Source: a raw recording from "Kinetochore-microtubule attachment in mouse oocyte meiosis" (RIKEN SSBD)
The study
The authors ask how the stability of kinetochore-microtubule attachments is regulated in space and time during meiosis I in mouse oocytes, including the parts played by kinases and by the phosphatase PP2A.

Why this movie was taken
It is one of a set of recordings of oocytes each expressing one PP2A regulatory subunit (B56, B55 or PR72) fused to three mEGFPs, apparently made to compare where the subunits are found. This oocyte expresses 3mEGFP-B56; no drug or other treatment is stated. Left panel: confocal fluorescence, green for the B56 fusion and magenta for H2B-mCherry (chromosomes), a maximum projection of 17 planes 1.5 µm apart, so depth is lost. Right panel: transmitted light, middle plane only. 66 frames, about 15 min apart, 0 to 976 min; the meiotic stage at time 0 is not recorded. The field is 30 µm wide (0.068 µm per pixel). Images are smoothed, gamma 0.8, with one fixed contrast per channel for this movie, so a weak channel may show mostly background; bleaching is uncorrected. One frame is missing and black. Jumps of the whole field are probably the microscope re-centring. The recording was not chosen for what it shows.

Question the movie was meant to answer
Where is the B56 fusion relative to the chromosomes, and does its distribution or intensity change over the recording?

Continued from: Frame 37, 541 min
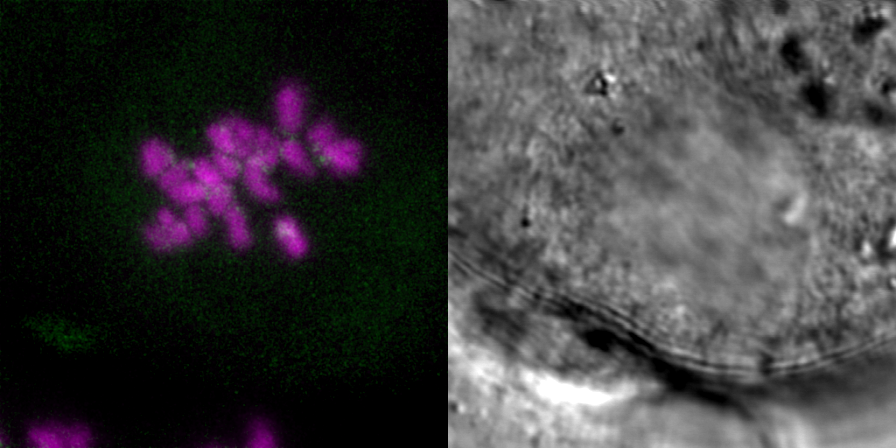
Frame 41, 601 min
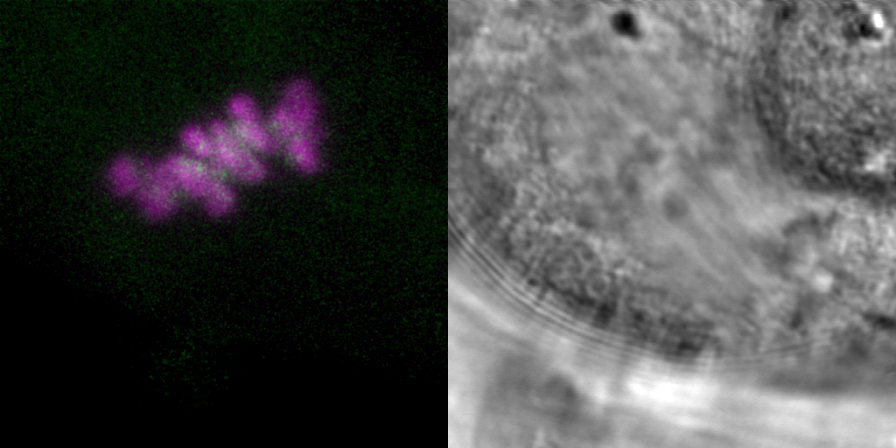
The oocyte's chromosomes are congressing into a metaphase II-like plate. The H2B-mCherry set stays about 15 µm long but thins from roughly 11 to 7 µm. Most of this happens by 571 min, as the isolated chromosome rejoins, and stragglers at one end are drawn in by 586 to 601. Striations in the granule-poor zone now run roughly across the band, as expected of a bipolar spindle, though a turn toward a side-on view could exaggerate the thinning.

3mEGFP-B56 on the chromosomes about doubles between 541 and 601 min while the diffuse pool does not rise, so PP2A-B56 is being recruited as the plate forms; relative to H2B-mCherry it now exceeds its meiosis I peak. The signal is strongest along the plate's midline and weaker on the chromosome arms that project outward, whereas in meiosis I sharp foci sat at outward-facing bivalent ends. This suits sister centromeres held together at the equator. PP2A-B56 there could act on cohesion and stabilise attachments, but the blurred signal cannot separate inner centromere from kinetochore.

The elongated B56 body outside the oocyte persists to 586 min, favouring a midbody remnant over a transient aggregate. Its fading at 601 accompanies a field or focus shift, so disassembly is not established.

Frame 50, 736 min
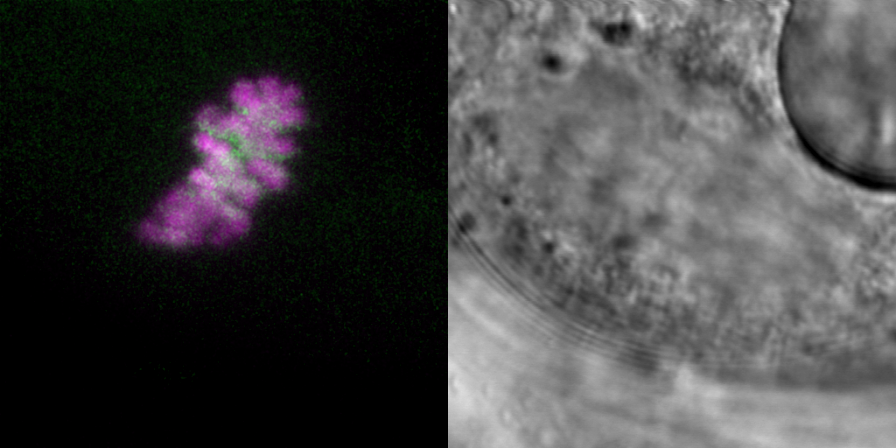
The oocyte is probably settling into metaphase II arrest, holding its sister chromatids together rather than separating them. The H2B-mCherry-marked plate stays about 14-15 µm long through 736 min, while chromosomes still shift within it and its outline alternately broadens and narrows. It also turns by roughly 25-30°, mostly by 661 min; intermittent striations across it suggest the spindle turns too, though the whole oocyte could have rotated. The absence of anaphase over 135 min fits the known arrest in which Emi2 restrains APC/C, but neither was measured.

3mEGFP-B56 on the plate about doubles again from 601 to 736 min with no matching rise in the diffuse pool. H2B-mCherry brightens too, so a better optical position explains part of this, but B56 still gains about half relative to H2B. It is strongest along the plate's middle with weaker signal on the arms; some of it reaches the flanks at 721 min, but the midline dominates again by 736, so tilt is likelier than relocation. In other mouse oocytes Sgo2, which recruits PP2A, leaves the pericentromere at meiosis I exit and returns at high levels by metaphase II (PMC12436617), which this matches. The same work found cohesin not robustly protected in metaphase II, so the pool may serve attachments more than cohesion.

The B56 body outside the oocyte is detectable again at 676-691 min, so its fading at 601 was not disassembly.

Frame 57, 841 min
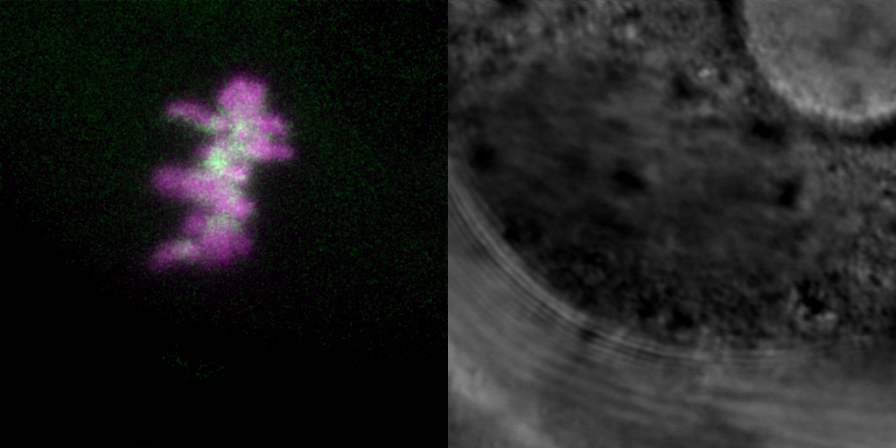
The oocyte remains in a metaphase II-like arrest, but its plate is dynamic: individual chromosomes leave and return without the two sets of sisters separating. One H2B-mCherry rod swings out from the cortical end by 751 min, lies fully clear at 766, about 5 µm from the plate's midline, touches the plate again by 781, still projects at 796 and is aligned by 811. At 766 min its B56 is concentrated in the half facing the plate, probably its centromere end. Such an excursion and recovery suggests its kinetochore-microtubule attachment was lost or unbalanced and then corrected, although attachment is not measured.

At 826 to 841 min several rods project again, mostly on one side by 841. Their inner ends stay near the midline, so these may be chromosome arms swinging outward rather than chromosomes leaving. The plate also turns another 15-20°, probably with its spindle.

3mEGFP-B56 on the plate climbs further, by roughly a third between 736 and 796-826 min, with a smaller gain relative to H2B-mCherry, then looks lower at 841 when both labels dim, probably a change of depth. Projecting arms carry some B56, but less for their chromatin than the midline. This supports a lasting centromeric pool that is still being added to; tighter overlap or a more edge-on view could add to the brightening. The B56 body outside the oocyte persists faintly.

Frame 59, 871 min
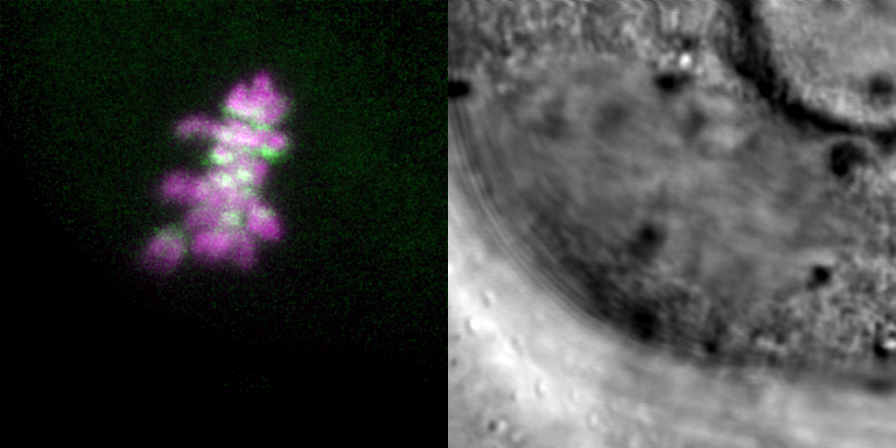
The oocyte holds its metaphase II-like arrest: after another 30 min its sister chromatids have not separated into two sets, and the H2B-mCherry plate keeps its roughly 14 µm length. The rod at the cortical end now looks like a nearly detached body about 4 µm from the midline. It was already protruding at 841 min, so it may be drifting out through an unbalanced attachment, as the earlier excursion suggested, or its connection may lie out of view in projection. Two other rods on the same side persist in place, which favours stable arms projecting from aligned chromosomes over continuing escape.

3mEGFP-B56 now resolves into discrete foci along the plate, where it looked like one bright midline patch. One focus lies on the flank away from those rods, and weaker signal marks the plate-facing edge of the outlying body. PP2A-B56 therefore probably stays at individual centromeres or kinetochores, including that of the unaligned chromosome. Relative to H2B-mCherry the chromosomes carry about as much B56 as at 841 min, so the sharper foci reflect how chromosomes are spread in projection rather than new recruitment, and the pool built up during the arrest is kept.

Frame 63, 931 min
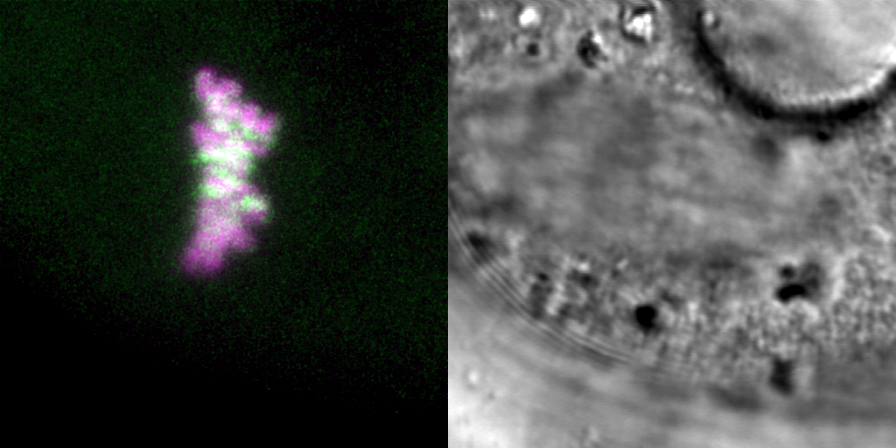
The oocyte still holds its metaphase II-like arrest, and the chromosome that lay apart at the cortical end has returned to the plate. The H2B-mCherry body joins the plate as a tail by 886 min, draws in through 901 and lies at the plate's end by 916. Like the earlier excursion, this fits an unbalanced attachment being corrected, so it was not drifting further out.

The plate narrows from about 10 to 5-6 µm while staying near 14 µm long. The two projecting rods are largely gone by 931 min, so they were not fixed arms. Rods project on both sides at 916, suggesting that arms swing or the plate turns; a more edge-on view could exaggerate the narrowing.

3mEGFP-B56 foci stay mainly in the plate's central part, with some at its flanks, and neither sister separation nor sustained B56 loss is seen. PP2A-B56 thus probably remains at centromeres or kinetochores while alignment is corrected. The B56 body outside the oocyte is undetectable from 916 min, possibly through focus or field drift.

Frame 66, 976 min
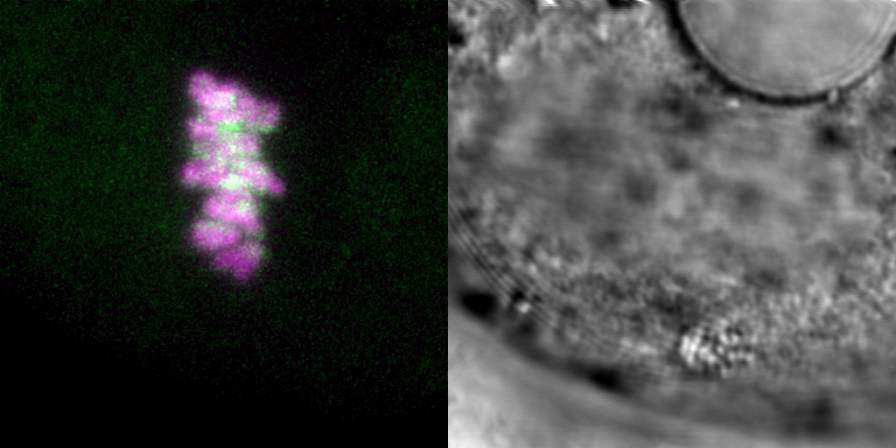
The oocyte ends the recording still in a metaphase II-like arrest, about 375 min after its plate formed, with chromosomes shifting but no separation of sisters. The H2B-mCherry plate stays near 14 µm long and broadens from about 6 to 7-8 µm as rods project from both flanks. Its cortical end forks at 946 min, but the gap closes by 961, so this was probably arms splaying or a turn in view, not the start of anaphase. By 976 min the rods lie in a ladder across the plate, as expected of arms pointing toward both poles from centromeres held at the equator.

3mEGFP-B56 stays strongest along the midline; foci on one flank at 961 min are largely gone by 976, which favours tilt over relocation. The total B56 on the chromosomes at 976 is the same as at 931 min, so the build-up has levelled off without loss. Over the whole recording, B56 concentrated at outward-facing bivalent ends in meiosis I, fell at anaphase I until no chromosomal foci remained at 435 min, and returned in meiosis II to a midline pool that outgrew the meiosis I one. PP2A there may stabilise attachments and contribute to sister cohesion.

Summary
The oocyte resumes meiosis, divides once and stops in what is probably metaphase II arrest. Its envelope breaks down by 15 min, and condensing chromatin resolves into bivalents by 75 min. These disperse, form a ring by 165-180 min and then line up loosely along a presumed spindle, as attachments probably become bi-oriented. PP2A-B56 begins to gather at probable kinetochores at 105-120 min and keeps accumulating until about 360 min; there it could oppose Aurora kinases and stabilise attachments.

Homologues separate between 390 and 405 min, probably through APC/C and separase. The retained set packs together by 435 min, and polar body extrusion is supported by 496 min. Without decondensing, the chromosomes disperse by 480 min and form a second plate by 601 min. Sister chromatids then stay together to 976 min while individual chromosomes stray and return, consistent with Emi2-type arrest. Spindle forces, APC/C, separase and Emi2 are inferred from other work; microtubules, kinetochores and enzyme activities were not measured.

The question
The movie answers clearly that B56 distribution changes, but only partly where it binds. At 0 min the fusion is strongly excluded from the nucleus, which holds about a sixth of the cytoplasmic level; it enters by 15 min. Specks at 105-120 min become recurrent foci by 150-195 min, at bivalent tips and outward-facing ends (210-390 min). They peak near 360 min, drop at 405, survive at 420 only as a faint row on the chromosomes' pole-facing side, and are undetectable at 435 min. Foci return from 480 min, and from 601 min the signal is strongest along the plate's midline, with less on the arms. B56 on the plate rises about threefold from 601 min to 931-976 min, and about twofold relative to H2B-mCherry, while the diffuse pool does not rise with it. Bleaching cannot explain this, and overlap, tilt or depth explain only part, so continued recruitment is likely. A sibling B56 oocyte with a second plate shows the same rise, and one expressing a B55 fusion does not. Kinetochore and inner centromere remain indistinguishable without a marker.

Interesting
Single chromosomes leave the second plate and return (751-811 and 841-916 min). Attachments may keep being lost and corrected during arrest. I am fairly sure of the movements, less of the cause. Labelled microtubules and kinetochores, with Aurora or PP2A inhibition, would test this.

B56 keeps building up on chromosomes during the arrest, past its meiosis I peak. Sgo2, which recruits PP2A, returns at high levels by metaphase II in other mouse oocytes, yet cohesin there was found not to be robustly protected (PMC12436617), so this pool may mainly serve attachments. I am fairly sure of the rise, unsure of its role. Sgo2 depletion and a B56 mutant unable to bind BubR1 would separate the possibilities.

The oocyte enters anaphase I with a plate still 10-12 µm deep. The spindle checkpoint may tolerate imperfect alignment, as known in oocytes, but projection and tilt could exaggerate the depth. I am moderately sure. Three-dimensional kinetochore tracking with Mad2 and securin reporters would show whether the checkpoint was satisfied.

A B56 patch near the division site at 420-450 min is followed by an elongated body between oocyte and polar body at 480 min, seen again outside the oocyte for hours. Three other oocytes with this fusion form a similar body between their separating chromosomes, and one with a B55 fusion does not, so a midzone or midbody pool of PP2A-B56 is likelier than a chance aggregate. My confidence is moderate. Tubulin or MKLP1 co-labelling, with endogenous B56 staining and an mEGFP-only control, would test it.

